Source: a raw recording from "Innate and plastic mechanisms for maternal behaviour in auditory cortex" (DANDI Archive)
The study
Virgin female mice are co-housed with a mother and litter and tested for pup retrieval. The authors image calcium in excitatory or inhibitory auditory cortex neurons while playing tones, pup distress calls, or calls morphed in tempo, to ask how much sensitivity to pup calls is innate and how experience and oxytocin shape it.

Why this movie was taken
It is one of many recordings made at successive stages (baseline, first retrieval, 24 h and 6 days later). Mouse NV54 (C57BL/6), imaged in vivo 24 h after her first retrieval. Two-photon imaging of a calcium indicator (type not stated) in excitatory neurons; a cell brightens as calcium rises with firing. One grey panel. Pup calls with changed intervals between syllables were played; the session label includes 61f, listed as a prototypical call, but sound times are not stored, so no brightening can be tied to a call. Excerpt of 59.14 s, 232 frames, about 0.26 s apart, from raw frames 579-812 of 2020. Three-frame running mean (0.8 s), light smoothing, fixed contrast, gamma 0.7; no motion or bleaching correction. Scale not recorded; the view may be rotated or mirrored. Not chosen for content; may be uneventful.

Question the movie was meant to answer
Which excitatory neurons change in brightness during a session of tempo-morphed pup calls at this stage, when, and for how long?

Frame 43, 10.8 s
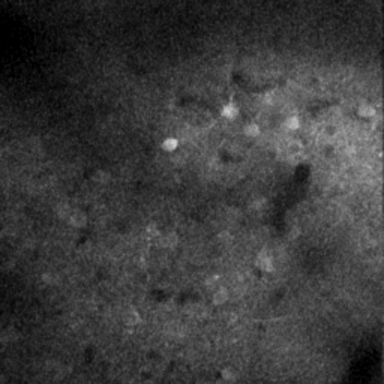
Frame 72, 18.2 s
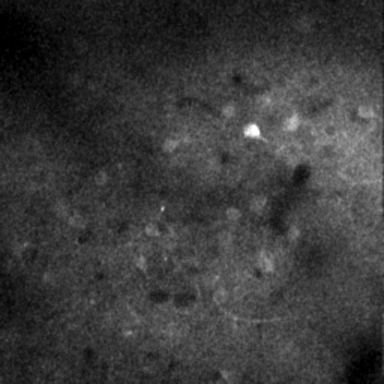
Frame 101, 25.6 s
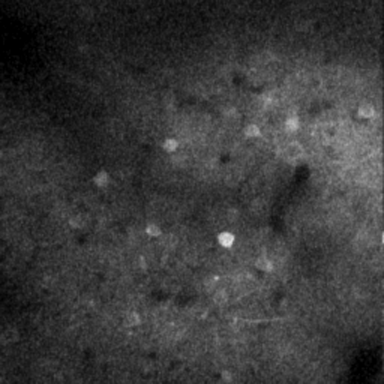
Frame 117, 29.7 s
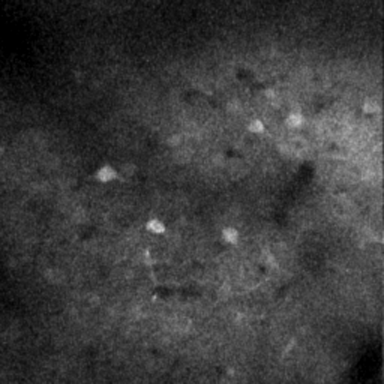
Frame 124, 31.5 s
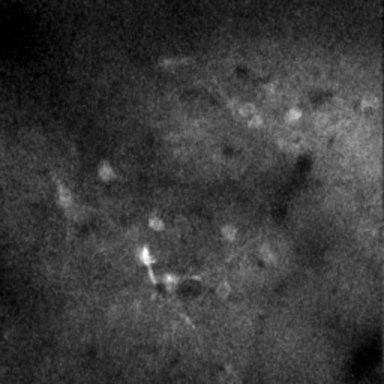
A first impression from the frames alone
One excitatory neuron fires once per 40 imaging frames, six times out of six. Seen: flare onsets near 5.4, 15.6, 25.6, 35.8, 46.3 and 56.3 s, with soma and processes lighting while the right-hand neighbour stays nearly steady. The spacing holds through the motion episode, which has no such rhythm. The summary reports the same spacing and cycle position for a neuron at about this place in other stages. Inference: this is probably a reliable response to a scheduled event, most likely a sound, present before pup experience. Scanner or equipment noise on the same schedule is not excluded.

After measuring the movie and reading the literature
A neuron flares on schedule across three sessions
In one mouse, a neuron in the hearing part of the cortex lit up every 10.2 seconds, in 6 of 6 cycles in each of three sessions (before pup experience, one day after and six days after first pup retrieval), probably because a sound was played then; that it is the same cell in the first session is likely but not proven.

Three things cannot be tested here: there is no sound log, no silent trial and no record of the animal's movement. "Response to a sound" therefore stays an inference.

What is seen is firm. The lower of two touching neurons brightens in 6 of 6 cycles, at movie frames 22, 63, 102, 142, 183 and 222. Counted in raw frames, every flare begins zero or one frame after a multiple of 40, and 40 stands well above other periods from 15 to 60. The touching upper cell fires once, on its own. Tissue brightness and image shift have no matching pulse. Small bumps near frames 135 and 164 mean the cell is not silent between flares, and 45 of 47 outlined cells do not follow the schedule.

The decisive test is the same mouse's other sessions. At the place predicted by registration alone, the cell rises in 6 of 6 cycles before co-housing and 6 of 6 at six days, all at the same raw-file phase. Its weakest rise beats all but about 0.01% of pixels in each movie. One six-day cycle is blurred by movement, leaving 17 clean cycles of 18. The excerpts start at different cycle positions, so cutting and averaging cannot create this; they do limit the sample to 6 cycles of a probable 50 per session. An internal rhythm has no reason to restart at the same file frame three times. File lengths of 2020 and 820 frames fit trials of 40 frames plus 20 (inferred). A sound every 10.24 s is the simplest cause, though a click or startle with each trial would look alike.

The match between 24 h and six days is strong. The baseline match is weaker: the plane differs, the profile is smaller, and other weakly locked profiles are present. A second cell follows the schedule at 24 h and six days, but its baseline repeat failed my strict position test. None of 71 outlined cells in three other mice rises in every trial at any phase, so the claim covers one mouse.

Which tempo was played on each trial is unknown, so tempo tolerance and pup-call selectivity are untested. Flares look longer at later stages, but clipping, plane and time in session differ.

The source paper could not be opened. The nearest opened paper shows identified auditory cortex neurons with day-to-day stable responses to complex sounds; sparse reliable responders are also known. What is left is one clear example spanning first retrieval, and a likely way to recover the missing sound times in this mouse's recordings.

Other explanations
1) Scheduled equipment: an optical artefact is excluded, since neuropil and nearly all cells do not change; an audible click or other cue with each trial is not excluded without silent trials; about 5%. 2) Startle or movement at each sound: image shift has no fixed peak, but movement was not recorded; about 4%. 3) Intrinsic 10 s rhythm: below 1%, because the same raw-file phase recurs in three acquisitions. 4) Motion or focus: below 1% for the pattern; only 6-day raw 320 is compromised. 5) Chance: about 0.05 for the main movie after harsh correction, about 2e-7 for each further movie at a preset phase (rough estimate). 6) Processing: the 3-frame running mean, smoothing and fixed contrast cannot make a 40-frame period in one cell; they shift apparent onset by about one frame and clip peaks. Excerpting cannot explain the lock, since excerpts start at cycle positions 19, 13 and 20; it does limit the sample to 6 cycles each.

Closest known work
Nearest opened: PMC9347310 (passages): identified L2/3 excitatory auditory cortex neurons in awake mice followed over days 1-5, with complex-sound responses more stable than tone responses. Same: stable sound responses of identified cells across days. Left as new: one example in a pup-call session spanning first retrieval, with sound timing inferred. PMC7459331 (passages): sparse (~5%) L2/3 cells with large, trial-by-trial reliable responses to a trained sound, largely absent in untrained mice; differs: no conditioning here, and the response is likely present before pup experience. PMC4073926 (passages): rat A1 units respond reliably to USVs, including sped-up and slowed versions; male rats, electrodes. PMC8387235 (passages) and PMC13321355 (passages): pup-call responses and maternal plasticity; no comparable single-cell stability in the passages read. PMC7677212 (source, not openable): same recordings; only the abstract seen.

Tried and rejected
Longer flares with experience: width at half height 1.5-2.1 s at baseline, 1.8-4.4 s at 24 h, 2.8-5.6 s at 6 days; rejected because peaks clip, planes and contrast differ, and excerpts come from different parts of the session. A 20-frame schedule: no response at +20 in the second cell. Second cell at baseline: at the position predicted from the target's 6-day and baseline shifts its weakest rise is only 1.2 grey levels, no better than 6.8% of pixels, so its baseline repeat is not claimed; at 6 days it holds (weakest 20.8, top 0.24%). Population-wide locking: pooled onsets not significant in the main movie (p=0.10) or baseline (p=0.67); 6-day p<0.001 peaks near phase 25, with cells brightening together in brief bands, probably shared movement or state. Other mice: nothing comparable; NV58 has one cell with onsets near phase 6-8 and one early event (p=0.01 uncorrected), and a weak group of pixels at phase 30 in NV39, neither followed up. My automatic ROI set missed the target at 6 days because it touches its neighbour, so that movie was measured at a hand-set and then a predicted position.

